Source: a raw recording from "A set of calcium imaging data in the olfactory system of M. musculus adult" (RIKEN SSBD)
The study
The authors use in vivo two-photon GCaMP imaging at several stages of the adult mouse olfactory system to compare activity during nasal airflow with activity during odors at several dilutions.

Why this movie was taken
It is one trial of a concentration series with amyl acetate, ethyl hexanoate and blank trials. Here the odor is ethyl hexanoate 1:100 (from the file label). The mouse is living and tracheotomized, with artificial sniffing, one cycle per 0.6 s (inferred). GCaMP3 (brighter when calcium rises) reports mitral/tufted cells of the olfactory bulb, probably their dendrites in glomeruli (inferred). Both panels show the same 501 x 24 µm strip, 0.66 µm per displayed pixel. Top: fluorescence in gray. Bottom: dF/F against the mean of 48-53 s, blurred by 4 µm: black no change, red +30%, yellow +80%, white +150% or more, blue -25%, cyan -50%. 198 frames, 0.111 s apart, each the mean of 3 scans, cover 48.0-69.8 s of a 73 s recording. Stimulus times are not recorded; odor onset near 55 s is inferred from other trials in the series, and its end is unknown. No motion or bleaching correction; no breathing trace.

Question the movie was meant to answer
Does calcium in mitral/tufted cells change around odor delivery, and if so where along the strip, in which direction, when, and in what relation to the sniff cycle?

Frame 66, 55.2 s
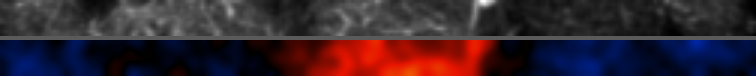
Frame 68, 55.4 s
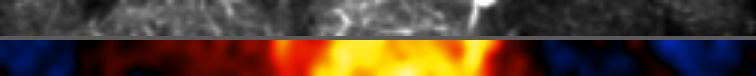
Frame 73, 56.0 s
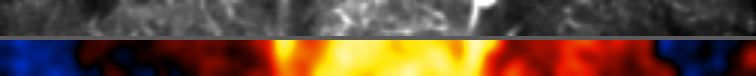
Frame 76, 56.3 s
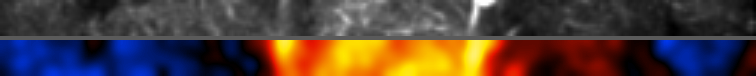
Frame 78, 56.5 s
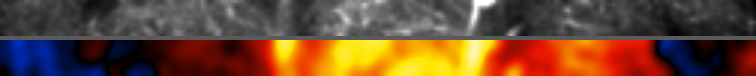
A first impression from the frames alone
The first zone's sniff phase appears to invert between its odor-onset response and its late reactivation. In the onset response the first zone rises with the airflow-driven patches: it is high at about 55.9-56.0 and 56.4-56.5 s and low at 56.2-56.3 s. On the inferred 0.6 s cycle this is the phase at which the large patch normally peaks. In the second activation it is high at about 66.5, 67.0, 68.4, 68.9 and 69.5 s and low at 66.7, 68.6, 69.2 and 69.8 s, nearly opposite. The outermost neuropil keeps its pre-odor phase to the end, so accumulated error in the assumed period does not explain the flip. The two activations therefore probably have different drives: a weaker effective odor input arriving later in the sniff, a different mix of tufted and mitral dendrites, or inhibition that releases once per cycle. The notes report opposite phases late in the movie, but not that this zone changed phase within the trial.

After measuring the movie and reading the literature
Glomerulus changes sniff timing within one odor trial
In the one strong ethyl hexanoate trial available, a patch of olfactory bulb tissue fired, went quiet and fired again, and the second time it pulsed at a different moment of the sniff cycle (about 0.23 s different out of 0.6 s); the cause is not known.

The count first: 1 zone in 1 of 1 ethyl hexanoate 1:100 trial. No second trial of this odor could be opened, and 0 of 3 amyl acetate trials shift in this direction. The cause is untested: there is no breathing trace, stimulus timing or cell identity.

Airflow makes this olfactory bulb tissue pulse about every 0.60 s even without odor. The first zone, probably a glomerulus, responds at 55.2 s, falls to baseline, and returns after about 65 s. Before odor its peak lies at about +120 degrees, together with the second zone. At onset it lies at +57 and late at -79: a difference of 136 degrees, 0.23 s, with a 95% interval of 106 to 166. Left neuropil changes by 2 degrees and the second zone by 24. Blank windows never differ by more than 36, and simulated fixed-phase responses by 26 at most. Lateral motion, gap light, detrending and window choice do not explain it. Averaging of three scans is the same in every epoch.

So the change is real in this trial. It is not a full inversion, and onset rests on only three to four cycles; a plain list of peaks shows a smaller, less consistent difference.

On the interpretation, I first favored a smooth slide of phase during the odor. A further test went against that. The adjacent dark strip keeps its early phase for some 4 s, loses its modulation at about 61 s, and re-emerges nearly opposite. The bright spot passes through an amplitude minimum at about 58.6 s. The first zone keeps its onset phase to 57 s and then has almost no rhythm until 65 s. This favors replacement of one component by another, in line with the first reader's two drives. But the late phase is present next to the zone about 5 s before reactivation, so the change is not tied to reactivation. A formal two-component fit was inconclusive. Excitation, release from inhibition and rhythmic suppression cannot be told apart, nor can tufted and mitral contributions.

In 3 of 3 amyl acetate trials the zone's phase also differs between onset and late windows, but returns towards pre-odor; the blank is stable.

The nearest paper that I opened reports earlier firing of mitral cells during odor. What is left is a large change between two responses of one zone in one trial. The likely source paper concerns phase coding and was not readable. This is a new case of a known kind.

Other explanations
1. Continuous phase advance within one drive (about 20%): spot and first-zone fits do pass through intermediate phases, but amplitude collapses there and the strip does not slide.
2. Rhythmic suppression on a tonic rise (about 15%): late phase is about 160 deg from the zone's pre-odor phase; cannot be separated with calcium alone. It could also be what the second component is.
3. Weaker effective odor input arriving later in the sniff (about 5%): modulo one cycle, -136 equals +224; unresolved by phase alone.
4. Fit bias or chance (about 5%): simulation at most 26 deg, blank at most 36, bootstrap CI -166 to -106.
5. Clock drift: left -2, second +24, so not the cause.
6. Motion or stray light: sniff-locked lateral motion at most 0.06 px; gap subtraction leaves +51/-85. Motion in depth was not testable; in the blank no shift occurs.
Tufted versus mitral mix: untested, not separable in summed neuropil.

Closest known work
Nearest opened: PMC7378796. Putative mitral cells fire earlier in the sniff during excitatory odor responses (206.7 vs 268.6 ms); putative tufted cells hardly shift. Same: odor-evoked advance against the pre-odor phase. Left as new: in one glomerulus-like zone the onset and late responses of a single trial differ by about 136 deg, with the second phase nearly opposite to the airflow phase (1 trial).
PMC4672005 (opened, passages): response timing changes with concentration and adaptation across sniffs, by a few to about 12 ms in the passages read; no quiet gap and return.
PMC11908152 (opened, passages): non-monotonic mitral/tufted glomeruli explained by inhibition; relevant to the collapse and return; no sniff phase in passages read.
PMC6397952 (opened, passages): responses to concentration decreases; not phase.
PMC6597857 (opened, passages): single artificial inhalations, diverse timing.
PMC12236928 (opened, passages): early glomeruli inhibit later ones.
PMC3761593, odor afterimage: lead only, not openable.

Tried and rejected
Smooth slide as the main reading: weakened by the amplitude nulls and by the strip's hold-and-replace course. A formal two-component decomposition was inconclusive: its weights go negative at some times (strip after 61.6 s, -8 to -10 SE) because the two axes are nearly collinear for strip (170 deg apart). Full inversion: CI excludes 180. Clock drift. Detrending and simulation bias. Motion and gap light. Spot minus first zone: at 56 s the remaining phase is +162 to -176, noisy, so the spot's early phase is partly the zone's light; its phase near -40 to -60 at 59-62 s survives subtraction. Subtracting the mean of all other regions changes every phase because it injects their rhythm (pre -79, onset -7, late -86); discarded for this reason, but it does not support the claim.
Averaging: each frame averages 3 scans, giving 9 Hz, over five samples per 0.6 s cycle; the same averaging applies in all epochs and in the blank, so it cannot create an epoch-specific shift of 0.23 s, though it hides fast peaks and can round single-peak times by about 0.05 s. The bottom panel's baseline and blur were not used. The movie shows 48.0-69.8 s only, so the end of the late response is unseen.

